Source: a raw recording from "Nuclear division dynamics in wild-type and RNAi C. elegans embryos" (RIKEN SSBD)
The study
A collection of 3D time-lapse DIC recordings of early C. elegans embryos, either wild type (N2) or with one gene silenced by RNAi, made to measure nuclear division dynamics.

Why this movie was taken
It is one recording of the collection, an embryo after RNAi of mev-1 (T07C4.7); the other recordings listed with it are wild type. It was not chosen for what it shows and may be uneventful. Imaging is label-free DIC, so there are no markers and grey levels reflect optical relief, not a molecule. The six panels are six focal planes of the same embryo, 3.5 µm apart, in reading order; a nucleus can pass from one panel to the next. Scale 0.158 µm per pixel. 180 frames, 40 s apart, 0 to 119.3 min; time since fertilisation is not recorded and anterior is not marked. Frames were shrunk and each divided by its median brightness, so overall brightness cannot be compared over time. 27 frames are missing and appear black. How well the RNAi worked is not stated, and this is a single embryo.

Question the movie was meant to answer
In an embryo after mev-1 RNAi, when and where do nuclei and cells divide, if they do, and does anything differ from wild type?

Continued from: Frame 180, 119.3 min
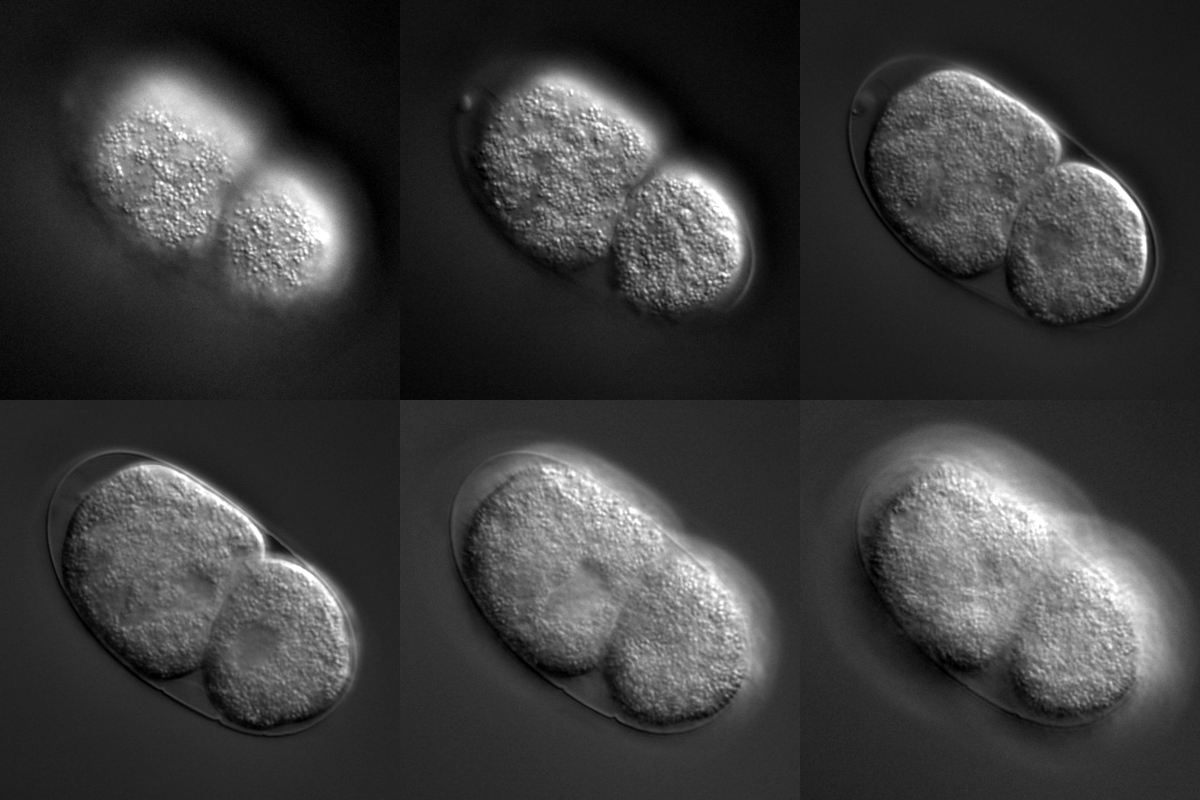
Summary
A C. elegans zygote polarises through cortical actomyosin, joins and centres its pronuclei with microtubules and dynein, then divides asymmetrically. At 0 min this zygote was pinched by a deep pseudocleavage furrow, with its two pronuclei already touching in the presumed posterior lobe. The furrow relaxed by 10.7 min. The pair moved about 10 µm, reached mid-cell and turned by 18.0 min, and lost its boundaries at about 22–25 min. The cell then stayed undivided while its granules churned and yolk separated from clear cytoplasm. Cleavage began at about 41–43 min, and by 48.0 min a boundary crossed every plane, leaving a larger presumptive AB and a smaller P1. From about 61–66 min P1 held a small round clear zone, probably a nucleus; AB's zones stayed diffuse. Each cell pushed out a temporary lobe and took it back, AB's by 60.0 min and P1's by 78–88 min. Neither divided again by 119.3 min, while yolk clumped in AB. Spindles, chromosomes and motors were not seen; their roles come from other work.

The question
The movie answers this partly. It shows one nuclear envelope breakdown, near mid-cell at about 22–25 min, and one cleavage, begun at about 41–43 min toward the presumed posterior and complete by 48.0 min. The frames at 18.0, 28.0, 40.7, 43.3 and 50.7 min show this. Chromosome separation was not resolved and only P1 regained a nucleus-like disc, so a successful nuclear division is unproven. Against four wild-type recordings of the collection, three steps differ. Centration took at least 18 min, where wild-type pairs caught off-centre needed about 2 min. Furrowing came 16–20 min after breakdown, not 2–3 min. AB had not divided 77 min after the first furrow, where wild-type AB divides within 12–15 min. The path of centration and the asymmetry of cleavage looked normal. One embryo of unknown temperature, knockdown and health cannot attribute the differences to mev-1.

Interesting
1. The zygote furrowed only 16–20 min after apparent envelope breakdown, yet its cytoplasm was moving vigorously, so the delay was not a general standstill. In other embryos, anoxia halts blastomeres in metaphase through the checkpoint protein SAN-1 (PMC1343549), and loss of the mitochondrial protein SPD-3 lengthens the step from breakdown to anaphase without needing the checkpoint (PMC10488725). I am confident of the delay, but not of its cause. Histone and tubulin markers with an ATP sensor, in several mev-1 and control embryos, would test this; checkpoint (mdf-1) loss would show whether the checkpoint imposes the delay.

2. AB and P1 kept reshaping and retracting lobes while arrested, and P1 probably re-formed a small nucleus while AB did not visibly do so. Cortical contractility may outlast cell-cycle progress, and chromatin may have been shared unequally. I am confident of the lobes and moderately so of the nucleus. Histone, lamin, NMY-2 and membrane markers would show what each cell inherited and whether cortex reassembles before retraction.

3. Yolk separated from clear cytoplasm before the late cleavage, when granules were churning, and again in arrested AB, when they moved little. Two different causes may be at work, such as active microtubule forces first and weak mixing later, though declining health is equally possible; my confidence in a mechanism is low. Granule tracking with labelled microtubules, at lower light doses and after antioxidant treatment, would help separate these.

